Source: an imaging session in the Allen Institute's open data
# A motor cortex neuron earns water without clear learning, while its circuit slides back towards rest

A thirsty mouse had one neuron in its motor cortex coupled to a water spout, and the neuron brought the spout in on 83 of 93 trials. That looks like skill. Yet the neuron drove the spout no better during trials than it would have at arbitrary moments, and it did not clearly improve. Its signal at rest, minutes earlier, would have done as well, although the image was brighter then. Its clearest response came when the mouse resumed licking after a pause.

The clearest change over the 17 minutes lay in the cells around it. Early in the task they had lost much of the pattern in which they rose and fell together at rest. After about ten minutes that pattern came back, although the trials went on and the mouse still drank eagerly. This is one session in one mouse.

## The circuit and the experiment

Layer 2/3 of motor cortex is a recurrent network that combines sensory and thalamic input and passes its activity down to the layers that command movement. A brain-computer interface gives one of its cells, the conditioned neuron, a direct effect on the world. In published work with this task, mice raised that neuron's response about 2.2-fold within 40 trials, while most other cells changed little (Daie and colleagues, 2026, bioRxiv preprint).

Here, 26 hand-picked cells were imaged 150 micrometres deep in the primary motor cortex of a nine-month-old male, 58 times a second. The line carries the calcium indicator XCaMP-G, which brightens when a cell fires; each signal also includes some light from surrounding fibres. The records give neither the cell type nor the animal's earlier training. Fifteen cells were clearly active during 139 seconds of rest, meaning time without a task, which ended seven minutes before the trials. The other 11 were nearly flat, and I call them quiet cells. Response sizes below are percentages of a cell's typical brightness.

Before each trial the spout withdrew 7 millimetres, and about 0.75 seconds later a tone sounded. The spout then advanced whenever the conditioned neuron's brightness exceeded a fixed threshold, faster the brighter the cell. If it arrived within ten seconds, a lick released water; the mouse collected 80 such rewards. After a success, the neuron had to fall briefly quiet before the next trial could start. From trial 29 the spout was made 38% slower for the same activity.

One feature of the recording could pass for biology. During the task most cells brightened and dimmed together, raising the average correlation between cells from 0.10 at rest to 0.33. The abrupt steps in this signal kept time with the microscope's once-a-second motion check, so the likely cause is an automatic focus correction that overshot. The quiet cells served as a gauge of it, and it is removed from the responses below. It made up only 6% of the conditioned neuron's variance.

## Ongoing activity was enough to win

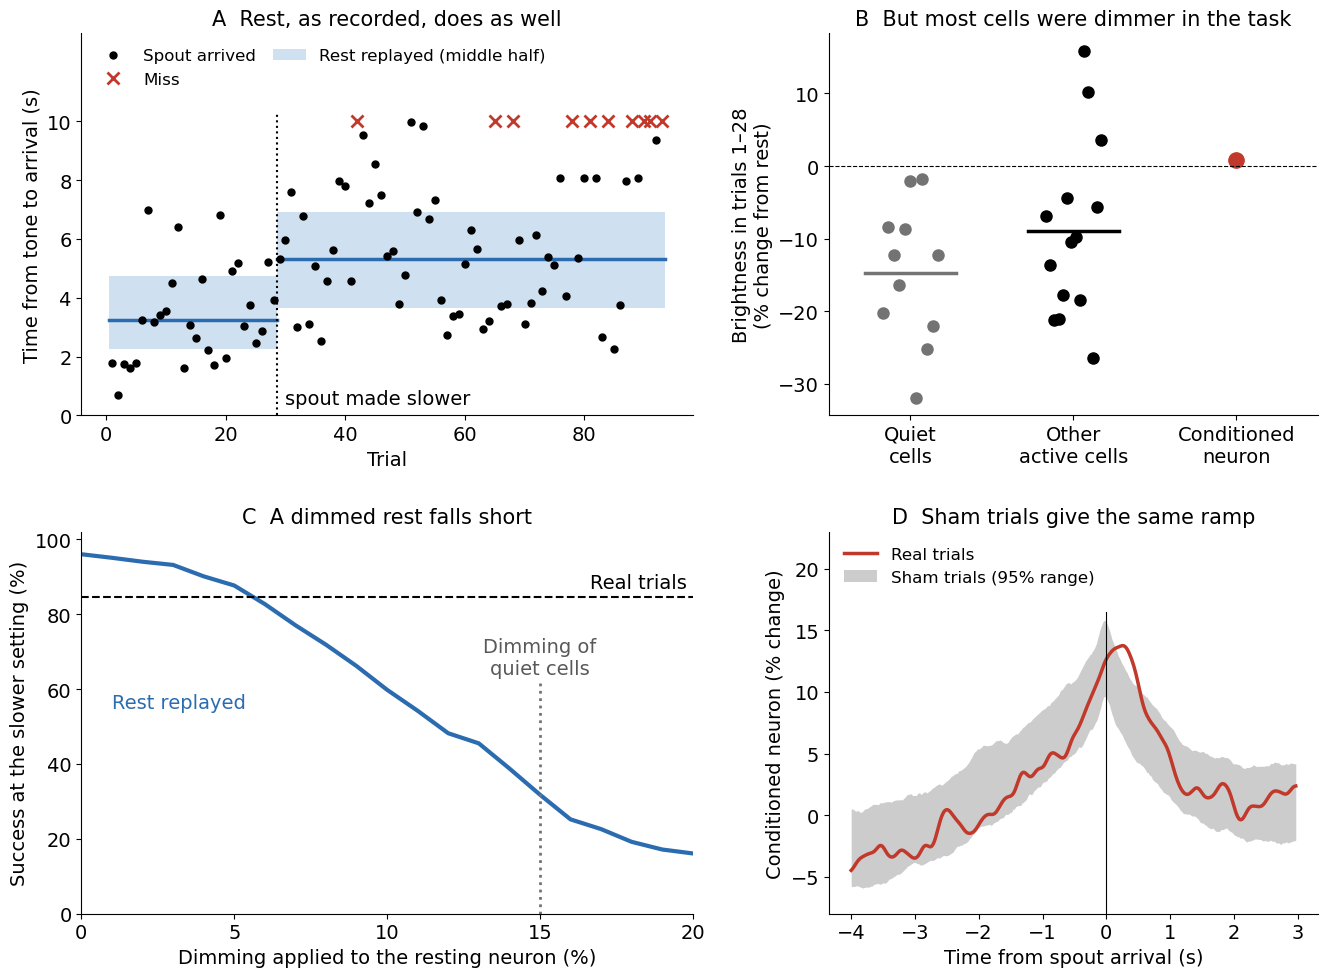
The conditioned neuron was above its threshold 73% of the time at rest. Replayed through the rule that moved the spout, that resting signal delivers the spout in a median of 3.2 seconds at the first setting. The working mouse took 3.1 seconds. At the slower setting, the resting signal takes 5.2 seconds and succeeds on 96% of attempts. The mouse took 6.0 seconds and succeeded on 85% (panel A). Given the neuron's task activity, the same replay reproduces about 90 of the 93 real outcomes.

Equal brightness need not mean equal firing, however. In the first 28 trials the quiet cells were already 15% dimmer than at rest, while the conditioned neuron held its level (panel B). Dimmed by that much, its resting signal would take about 8 seconds at the first setting and succeed on only a third of attempts at the slower one (panel C). The neuron may have escaped the dimming, which ranged from 2% to 32% among quiet cells; it was only half as sensitive to focus as they were. Or it may have fired more from the moment the task began.

Within the task, the neuron was at its best at the very start. In the first five trials it pushed the spout 2.3 times as hard as in the next 23, perhaps because the first rewards roused the animal. Its push barely changed in the 36 trials after the spout was slowed. Allowing for slight further fading gives an uncertain 16% gain, far short of the 61% needed to restore the earlier speed.

Averaged around the moment of arrival, the neuron climbs in a smooth ramp that looks like mounting effort (panel D). But the spout tends to arrive when the cell happens to be active, so any fluctuating cell would give such a ramp. Sham trials, begun at arbitrary moments during the task, give an 8.3% elevation in the last second, against 7.2% in real trials. They also finish as quickly, in 5.2 seconds on average against 5.3. The neuron's activity around reward showed no reliable growth across trials (rank correlation 0.10).

A plausible reason is that there was little to learn from. Reward can select a pattern of activity only if that pattern pays better than the alternatives, and here the neuron succeeded on 63 of the first 64 trials.

## The conditioned neuron bursts when licking resumes

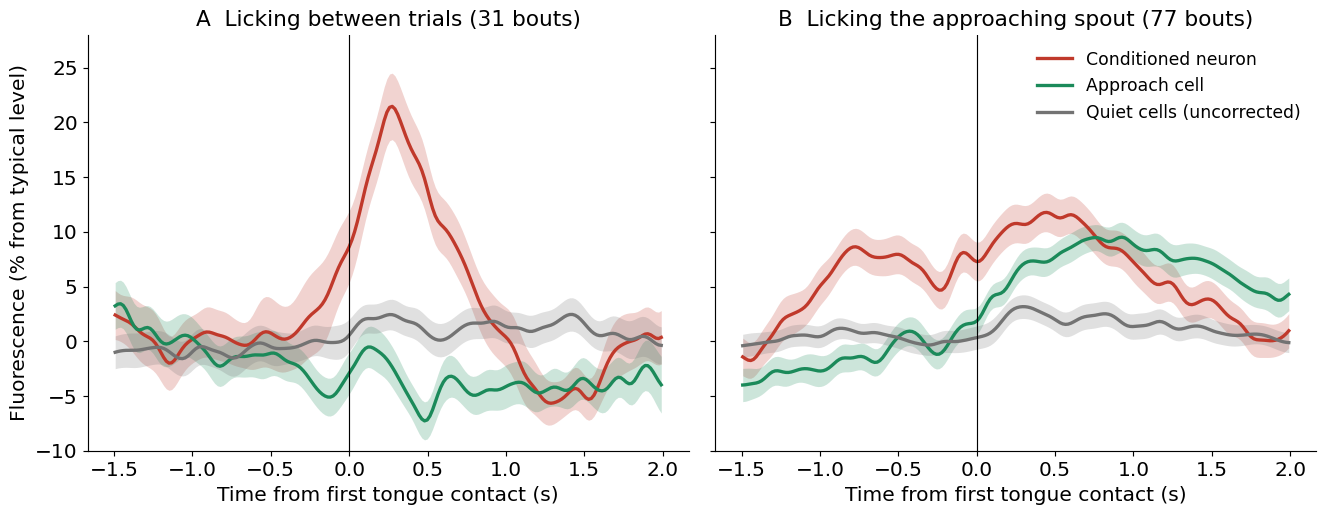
Between trials the spout stood still within reach, and the neuron could not move it. On 31 occasions, mostly early in the session, the mouse returned to lick it after a pause. The conditioned neuron rose in 27 of these bouts, peaking at 22% about 0.26 seconds after the first tongue contact (panel A). Over the first 0.7 seconds it averaged 15%, against 1% at arbitrary moments in the same intervals. The quiet cells changed by only 2%, so movement of the brain is an unlikely cause. The rise seemed to begin about a tenth of a second before contact, but that lead is too uncertain to show that the cell helps launch the tongue.

The burst belonged to the start of the bout. From 1 to 1.7 seconds after a reward the tongue was still striking five times a second, yet the neuron was back within 1% of its usual level. On 16 trials the mouse was slow to collect its water, and there the neuron burst with the delayed lick. A similar burst, on trials where licking began close to arrival, may explain the one place where real trials beat sham trials: just after arrival the cell stood at 12.5%, against 8.6%.

Not every bout brought a burst. When the mouse first touched the approaching spout during a trial, the neuron added only 3% (panel B), no more than in sham trials at the same point in the spout's travel. It was already elevated, as it had to be to bring the spout close, and the tongue may already have been reaching without making contact.

The cell probably receives input tied to starting a mouth or face movement, or to the touch that follows. Signals marking the start and end of licking bouts are known in the cerebellum (Gaffield and colleagues, 2022, eLife), which reaches motor cortex through the thalamus. That route is a guess here.

## A neighbour distinguishes one lick from another

The mouse did not wait for the spout to stop. On 74 of the 83 successful trials its tongue made contact before arrival, typically 0.6 seconds early, with 1.7 millimetres still to go. Earlier licks that fell short would have gone unrecorded.

One cell in the same field, the approach cell, rose by 7% with those anticipatory licks but not with licks between trials, where its 2% dip was within chance (green in the figure above). Water was not the cause, because the cell still rose by 6% in the 32 approach bouts that brought none within a second. Nor was it simply following the conditioned neuron. In the last second before arrival it stood 4.8% above its usual level, against 0.7% in sham trials. Its ramp, unlike the conditioned neuron's, depended on a real spout really coming.

So two cells in one patch of cortex favoured different licks. The approach cell may combine the movement with an expectation of water. It could equally respond to the moving spout against the whiskers, or to the longer reach of the tongue. Approach bouts were also more vigorous, with six licks in the first second against three or four, although longer bouts between trials still failed to recruit it.

## The trial begins before the tone

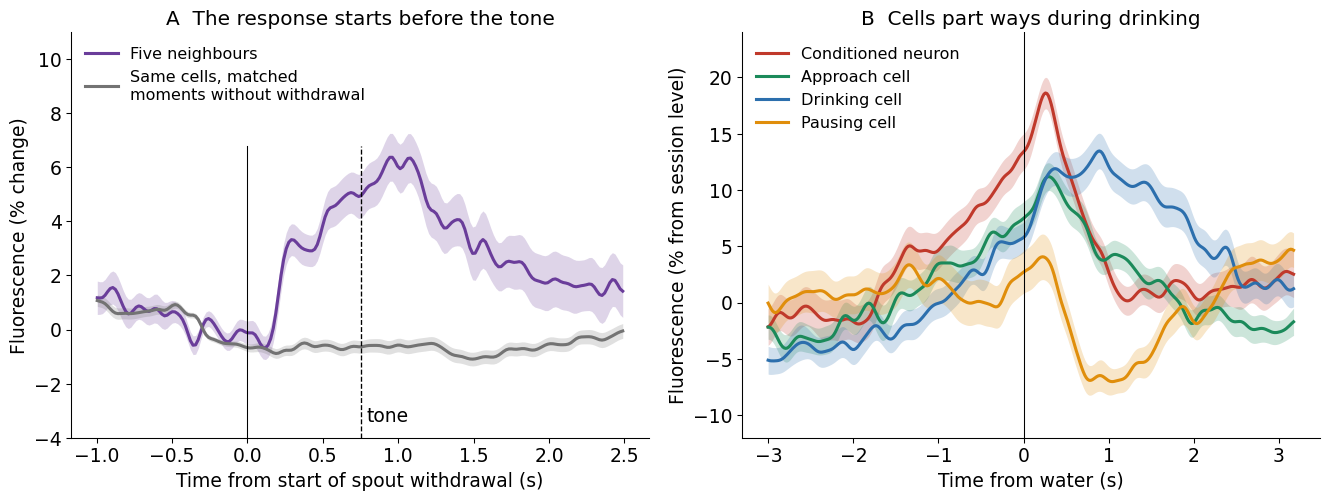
For this circuit, the first event of a trial was the spout's departure. Five neighbours of the conditioned neuron began to rise about 0.2 seconds after the withdrawal started, about half a second ahead of the tone (panel A). Each had gained between 3% and 5.5% before the tone sounded.

Because a new trial usually waited for the conditioned neuron to fall quiet, some rebound might be expected by chance. But at other moments when that neuron was equally quiet, the five cells did not rise. The conditioned neuron itself climbed 12% by just after the tone, of which rebound explains about 3 points. The opening of a trial thus gave the spout a small initial push, though not enough to make real trials faster than sham ones.

The withdrawal is a moving object, probably an audible one, and it reliably announces the next chance of water. The cells may be reporting the sensation or an orienting movement. Some quiet cells shifted by up to 2.4% in either direction at the same moment, which suggests that the animal did move and that a part of this small response could be mechanical. Activity in the second before withdrawal did not usefully predict how fast the trial would be: no active cell had a correlation with trial length beyond 0.23 in either direction.

## Cells rise together and let go in order

Four cells rose strongly around the reward, by 12% to 19% from their level a few seconds earlier, although the task itself favours a rise in the conditioned neuron. What set them apart was how long they lasted (panel B shows three of them). The conditioned neuron lost half its rise 0.7 seconds after water, the approach cell at 0.9 seconds, and a third cell at 1.3 seconds. The last, a drinking cell, peaked at 0.9 seconds and did not fall to half until 2.2 seconds, about when licking died away. The two ends of this order are firmly separated, while the middle two overlap.

Another cell did the reverse. This pausing cell rose by 9% when licking started between trials, but sank 6% below its usual level during steady drinking and recovered as the bout ended. About half of that dip also appeared in sham trials, so only part of it is specific to drinking.

A brief input at the start of a bout, a sustained input during it, and local inhibition recruited by the sustained cells could produce this arrangement. Differences in how cells clear calcium could also contribute to the order.

These averages describe a small part of the cells' lives. On trials set aside for testing, the timing of withdrawal, licks and water predicted 17% of the drinking cell's variance and 7% of the approach cell's. It predicted 15% to 19% of the conditioned neuron's, partly because that neuron set the timing. Six more cells reached 2% to 5%, and the remaining six active cells about 1% or less. Counting the quiet cells, 17 of the 26 carried no appreciable signal about these events.

## The resting pattern dissolves and returns

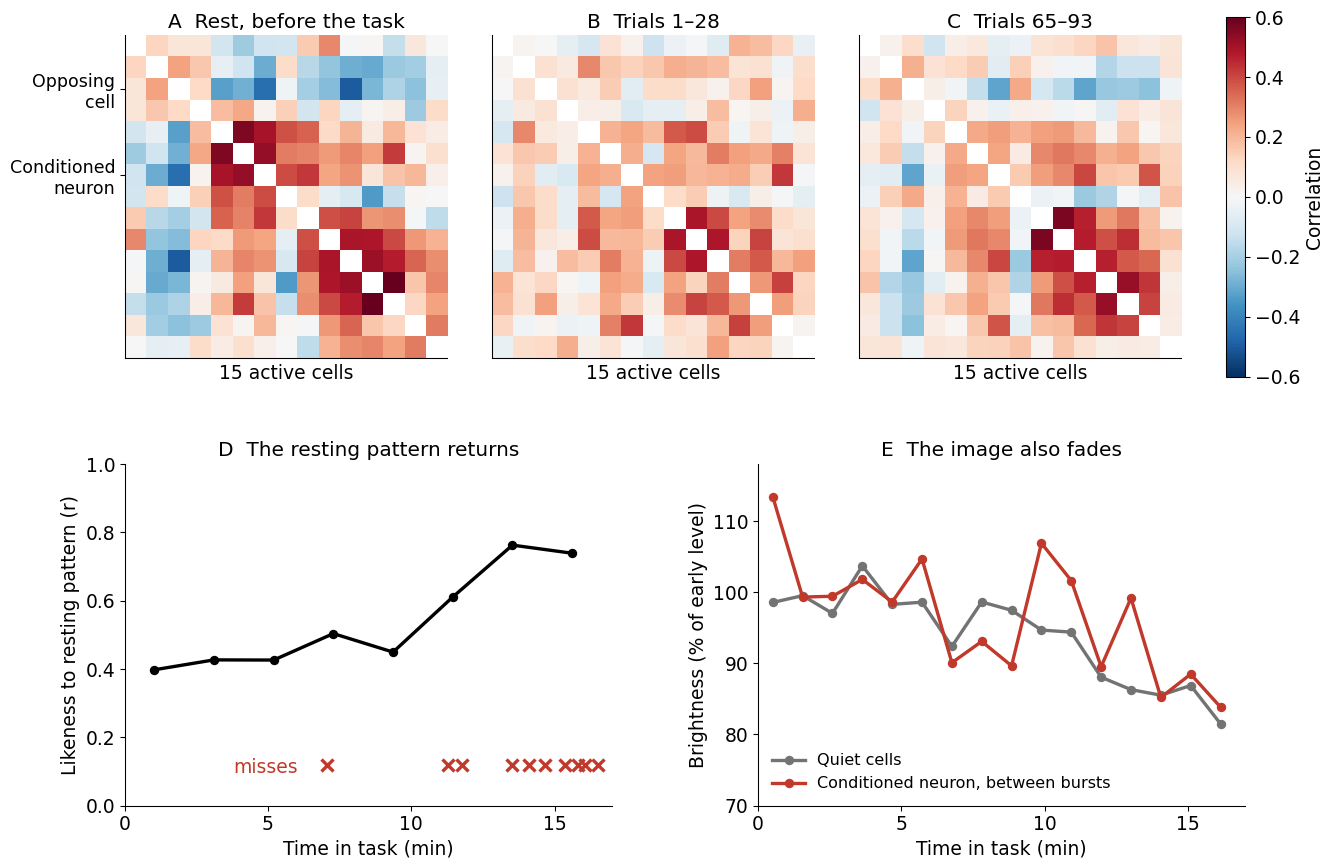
At rest the active cells were well organised (panel A). The conditioned neuron moved with two close partners. A second group, which included the approach cell and four of the five withdrawal cells, swelled together in episodes lasting several seconds. One opposing cell tended to be active when both groups were low.

In the first 28 trials much of this was weaker (panel B). The opposing cell's correlation with the conditioned neuron went from −0.45 to −0.06. The most tightly coupled pair dropped from 0.66 to 0.26. In the last 29 trials these two relations had recovered to −0.32 and 0.52 (panel C). Across all 105 pairs, the likeness to the resting pattern, itself a correlation, was 0.48 early, 0.53 in the middle trials and 0.80 late. Most of the rise came after the tenth minute (panel D), and none of 1,000 reshufflings of the trials gave so large a change.

This was not just a matter of more time spent without licking. The likeness rose from 0.41 to 0.79 in lick-free periods alone, and it reached 0.73 in late trials that succeeded. It held when any one cell was left out. With the focus signal left in, it was lower but still rose, from 0.23 to 0.56. The return was incomplete: the conditioned neuron never regained its two resting partners, whose correlations with it fell from about 0.5 to about 0.25 and ended there.

The conditioned neuron's fluctuations also slowed: its correlation with itself 1.5 seconds later rose from 0.17 to 0.45, near the resting 0.37. The five cells' response to the opening of a trial halved, from 8.3% to 3.8%, as did lingering licks in the third second after water. Both had mostly fallen by the middle trials, before the pattern returned, so they could reflect habituation as well as waning alertness. The mouse did not seem sated. It gave about 12 licks in the two seconds after water both early and late, and the neighbours' reward responses held up, at 11% and then 13%.

Rodent cortex is known to shift between large, slow fluctuations in quiet wakefulness and smaller, faster ones during activity (Poulet and Crochet, 2019, Frontiers in Systems Neuroscience). Mice also drift between engaged and disengaged states lasting minutes, which track pupil size and movement (Hulsey and colleagues, 2024, Cell Reports). My guess is that the early task held this circuit in a continuously active state. As arousal eased, the animal again alternated between stillness and activity, and cells that share those inputs again moved together. No change in synapses is needed. Pupil and body movement were not available to test this.

## Late failures have two likely causes

Nine of the ten misses fell in the last 29 trials. Five of them coincided with lulls in which the conditioned neuron stayed low for 8 to 11 seconds. Its longest lull in the first 28 trials had been 5.4 seconds. A ten-second deadline forgives a cell that fluctuates quickly, but a single long lull uses it up. A slower circuit can therefore fail more often even if its bursts are as large as ever.

The image also faded further (panel E). In those last trials the quiet cells were 14% dimmer than early in the task, probably through drift in focus or bleaching. The conditioned neuron's level between bursts fell by 12%, while its peaks barely changed. Because the threshold stayed fixed, fading probably made the task harder. Restoring that 14% would leave only one or two late misses instead of nine, and restoring half of it would leave three to five.

The full restoration would also bring the late trials down to a median of 3.7 seconds, faster than the middle trials. So the neuron may have been working harder against a dimming image, and the session cannot exclude this. The case against learning is strongest within the first 64 trials, over which the image faded by only about 4%. There the neuron was busy enough from the first trial, and a nearly perfect score required no clear gain in control.

